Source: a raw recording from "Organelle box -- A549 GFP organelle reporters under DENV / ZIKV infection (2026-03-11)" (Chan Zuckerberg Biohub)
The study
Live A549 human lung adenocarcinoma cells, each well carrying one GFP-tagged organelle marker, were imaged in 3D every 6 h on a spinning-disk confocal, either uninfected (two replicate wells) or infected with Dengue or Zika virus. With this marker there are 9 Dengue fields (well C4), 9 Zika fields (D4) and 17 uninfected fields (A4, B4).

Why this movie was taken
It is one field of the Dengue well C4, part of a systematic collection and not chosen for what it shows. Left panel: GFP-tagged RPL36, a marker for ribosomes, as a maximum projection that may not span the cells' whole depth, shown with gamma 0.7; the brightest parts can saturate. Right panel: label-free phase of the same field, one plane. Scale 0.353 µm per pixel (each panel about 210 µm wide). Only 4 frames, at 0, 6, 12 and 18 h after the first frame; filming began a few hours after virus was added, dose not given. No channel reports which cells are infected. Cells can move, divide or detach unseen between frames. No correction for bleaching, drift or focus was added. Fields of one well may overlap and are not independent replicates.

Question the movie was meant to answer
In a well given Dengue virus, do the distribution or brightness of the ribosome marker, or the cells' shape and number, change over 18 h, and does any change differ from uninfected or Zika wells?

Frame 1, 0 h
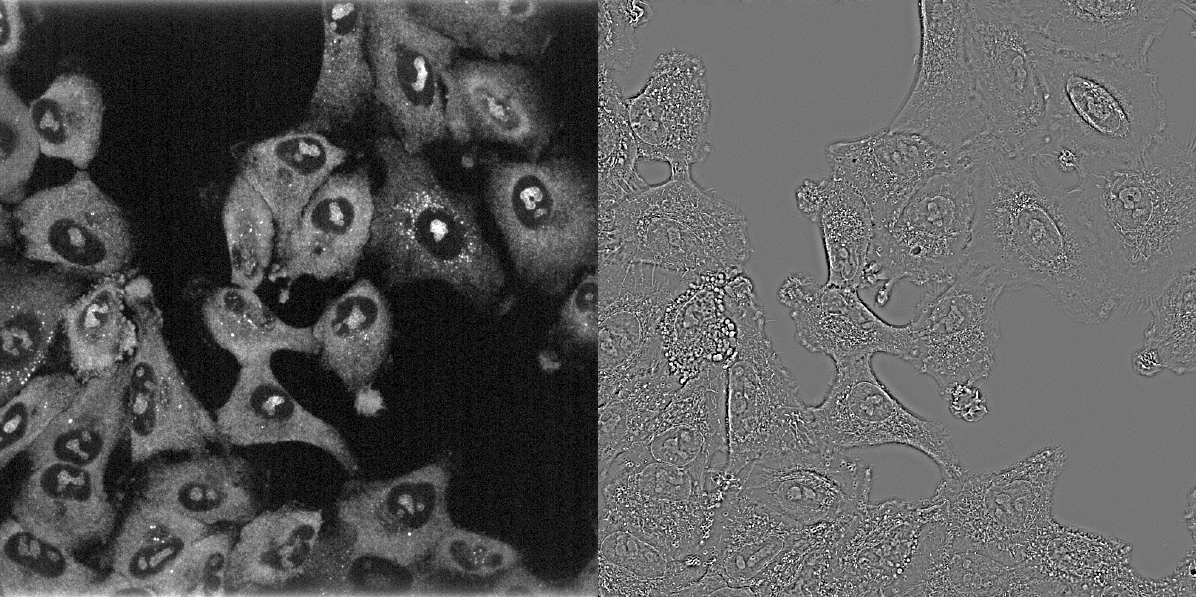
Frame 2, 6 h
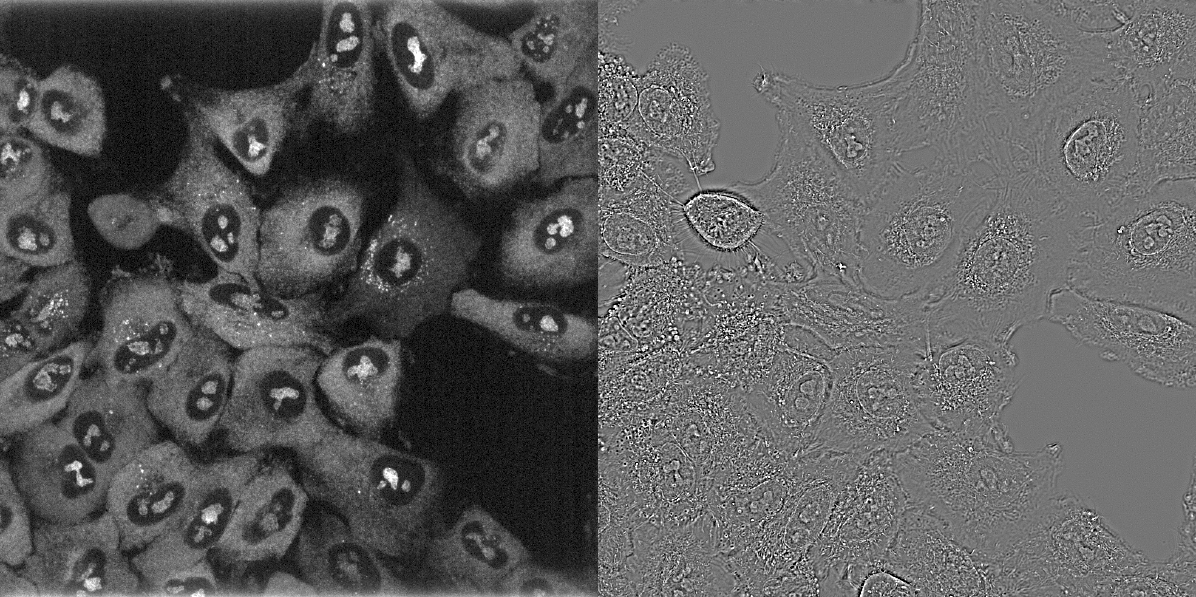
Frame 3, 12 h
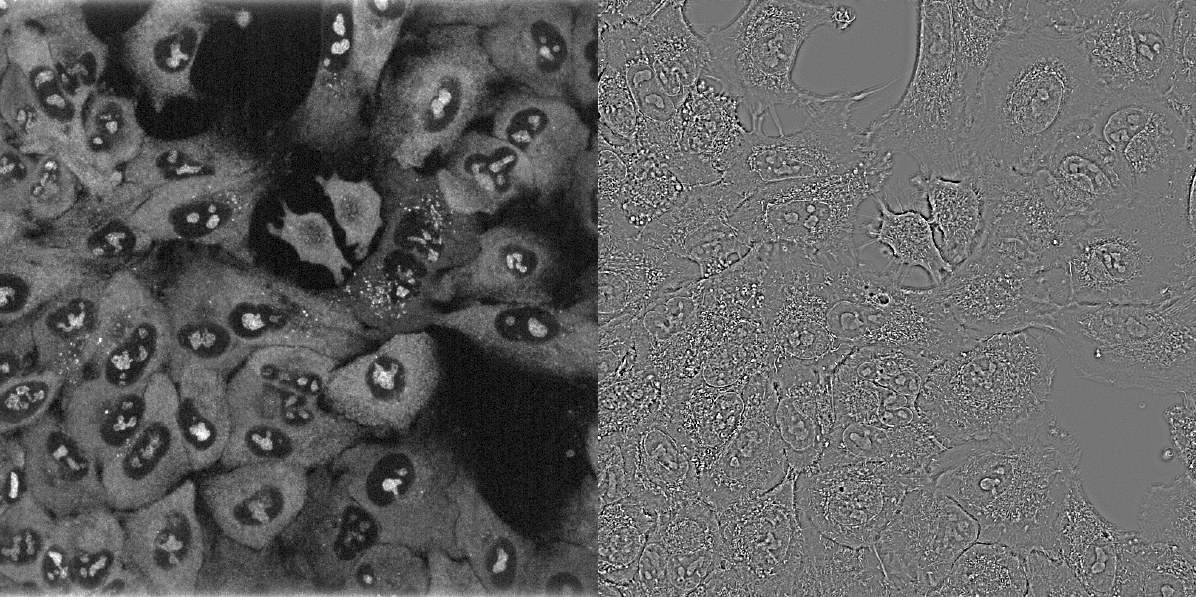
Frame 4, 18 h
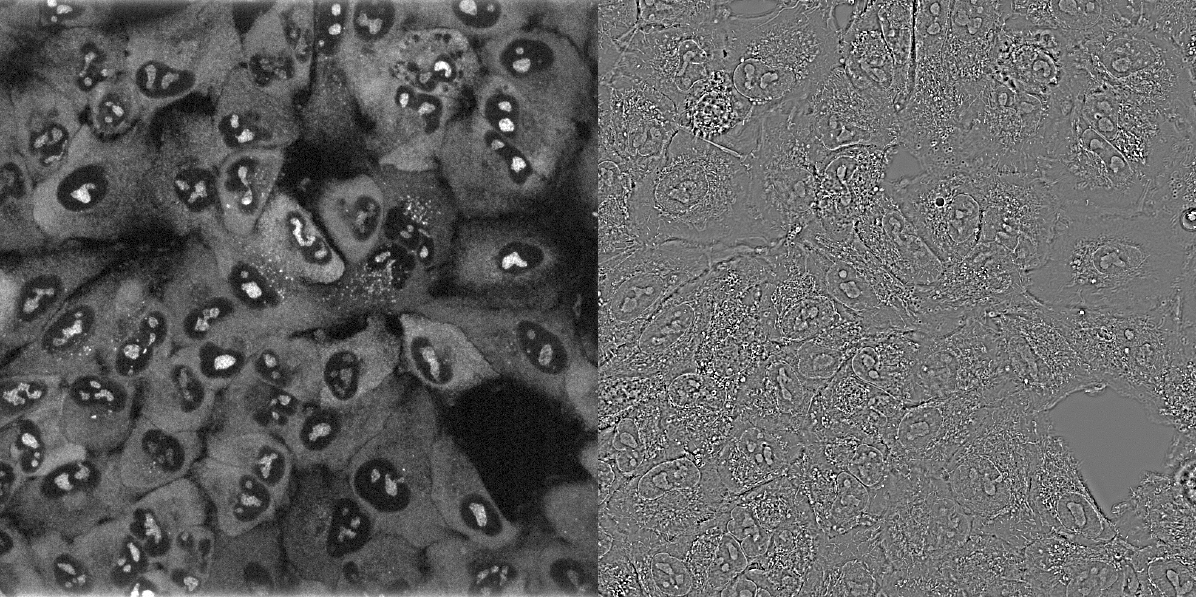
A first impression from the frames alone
Ribosome-excluding vacuoles crowd one nucleus while its nucleolus stays bright. At 18 h this cell has several rounded, RPL36-dark vacuoles around its nucleus, and phase shows a matching granular ring. The nucleolus is still among the brighter ones nearby, so swelling has come without visible loss of nucleolar RPL36. A cell in about the same place at 12 h has smooth cytoplasm, so if it is the same cell, the vacuoles formed within 6 h. The earlier notes found larger vacuoles in one other Dengue field and two Zika fields, and none in two uninfected fields. Known work links flavivirus infection to ER remodelling and, for Zika, to paraptosis-like vacuolation. That this cell is infected is a guess. A second nucleus just below could belong to the same cell, so a binucleate or stressed cell is an alternative.

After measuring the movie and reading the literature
Sudden vacuoles in a few Dengue-well cells
One lung cell in a well given Dengue virus is ringed by about ten ribosome-poor bubbles at 18 hours, and three neighbouring cells in another field of that well look more strongly vacuolated, while none were seen by eye in three uninfected fields; whether any of these cells is infected is untested.

What is untested comes first: no channel shows infection or the compartment's identity, no z-slices are available, and cells were not scored blind.

The cell is as described. At 18 h one rounded cell near the top of the Dengue field carries about ten ribosome-poor spots, roughly 1.5-3.5 µm wide, around a nucleus whose nucleolus is among the brightest in the frame. Single spots are no deeper than the darkest few percent of random cytoplasm, and automated detectors did not pick this cell out. As a hand-picked group the spots are darker and more enclosed than random cytoplasm, and phase shows rims and granules in the same places. Maximum projection tends to fill holes, but gaps between overlapping cells could mimic them. I judge them probably real vacuoles.

This cell's history is uncertain. A smooth cell with one nucleus lay there at 12 h; two nuclei are there at 18 h, the lower bent around the vacuolated body. Division, overlap or engulfment could all give this, so "formed within 6 h" is an inference.

The other movies matter more. In DENV_3, same well, three neighbouring cells at 18 h are packed with dark chambers with sharp phase walls; cells in about the same place looked smooth at 12 h, and the nucleoli are bright by eye. A fourth lies at the lower edge. One edge cell in ZIKV_2 has similar chambers in phase. By eye, 0 of 3 uninfected fields show a cell crowded with chambers, though isolated dark spots and lobed nuclei occur. With one well per virus and sparser uninfected fields, this is only a weak link with virus exposure. The detectors, which fail on visible vacuoles, do not separate the groups.

The best explanation is virus-associated swelling of a membrane compartment, possibly the ER as in paraptosis-like death; cause and compartment are inferred. A bright nucleolus means only that RPL36 remains there.

The record reports nothing of this kind and has no paper. The literature makes it largely expected: Dengue-associated vacuoles in blood monocytes, Zika paraptosis-like vacuolation, Dengue ER expansion over 20 h in live cells, and perinuclear bodies in unstained cells with Japanese encephalitis virus. I did not find live vacuolation of Dengue-exposed A549 cells with a ribosome marker; ten searches are a limited test.

Next: blind scoring of all 35 fields at matched confluence, z-slices, and NS3 or dsRNA staining with ER, LAMP1 and lipid labels. Equal frequency in uninfected fields, or antigen-negative vacuolated cells, would refute the viral reading.

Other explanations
1. Cell-in-cell, overlap or engulfment (about 0.2 for the main cell): for, a round phase-ringed body, a lower nucleus bent against it and one nucleus becoming two; against, no continuous dark gap around an inner cell. Not decided; needs z-slices.
2. Recent division or binucleate cell (about 0.4 that the two nuclei are sisters; compatible with vacuoles): one nucleus at 12 h, two at 18 h; the area test was box-limited and does not settle it. It would not explain the vacuoles.
3. Virus-independent stress, crowding, death or macropinocytosis (about 0.35): for, few cells, crowding, no infection label; against, none seen in 3 uninfected fields, which are sparser. Isolated perinuclear dark spots and lobed nuclei do occur in uninfected cells.
4. Lipid droplets (about 0.1): would also exclude ribosomes and look granular in phase; the rimmed chambers several µm wide in DENV_3 fit less well. Not tested.
5. Noise, display or gaps (about 0.1-0.15): single-spot depth overlaps noise; enclosure and phase agreement argue against it.

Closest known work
Nearest opened for Dengue vacuoles: PMC8121593 (passages read): Dengue exposure vacuolates blood monocytes at 24 h (82.5% against 24.1% in mock), linked to TNF-alpha. Same virus; different cell and proposed cause. 
Nearest opened for paraptosis-like vacuoles: PMC7508361 (passages read): Zika-infected human myoblasts, electron microscopy at 48 h. PMC9555206 (passages read): Zika-induced vacuoles in neural progenitors, increasing at 72 h. Both differ in virus, cell and method.
PMC9640912 (passages read): live Dengue ER reporter, perinuclear ER signal rises over 20 h; same virus and live timing, ER expansion, no vacuole passage returned.
PMC11496782 (section read): Japanese encephalitis virus in unstained Vero cells, large dark perinuclear ovals at 24 h matched to NS3 and KDEL (convoluted membranes); closest in imaging, different virus, cell and structure.
Monel et al. 2017, EMBO J (PMC5470047, NOT opened; known through citing passages): Zika causes massive ER vacuolation and paraptosis-like death in HeLa cells, fibroblasts and astrocytes.
PMC4018392 (search opening only): tick-borne encephalitis virus vacuolates Caco-2 cells with dilated rough ER.
PMC5709411 (search opening only): Zika infection disrupts nucleoli in neural cells, in contrast to the bright nucleolus here.
Left as new, if confirmed: live timing in Dengue-well A549 cells with a ribosomal marker.

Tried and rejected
Three automated dark-spot detectors: LoG flagged hundreds of noise spots everywhere; a compact-component detector missed most of the obvious DENV_3 vacuoles and most of the main cell's, and gave groups of 5 spots in an uninfected field; a joint GFP-dark/phase-dark detector was dominated by nuclear edges and cell borders. They do not separate the groups, and since they also fail on visible vacuoles they neither support nor refute a difference. A check gave, at 18 h, 644, 599 and 739 joint spots per unit cell area in virus fields against 346, 374 and 490 in uninfected; not used, because confluence differs and most spots are not vacuoles; at 0 h the groups overlap (477, 464, 549 against 508, 347, 551).
Nuclear areas were limited by hand boxes and are not used. Hand points in DENV_3 were partly misplaced (negative enclosure in two); there depth (p=6e-4) differed from random, enclosure differed with mixed direction, and phase texture did not differ (p=0.57). So the DENV_3 vacuoles rest on sight, not on that test. A check gave no output and was rerun as a check.

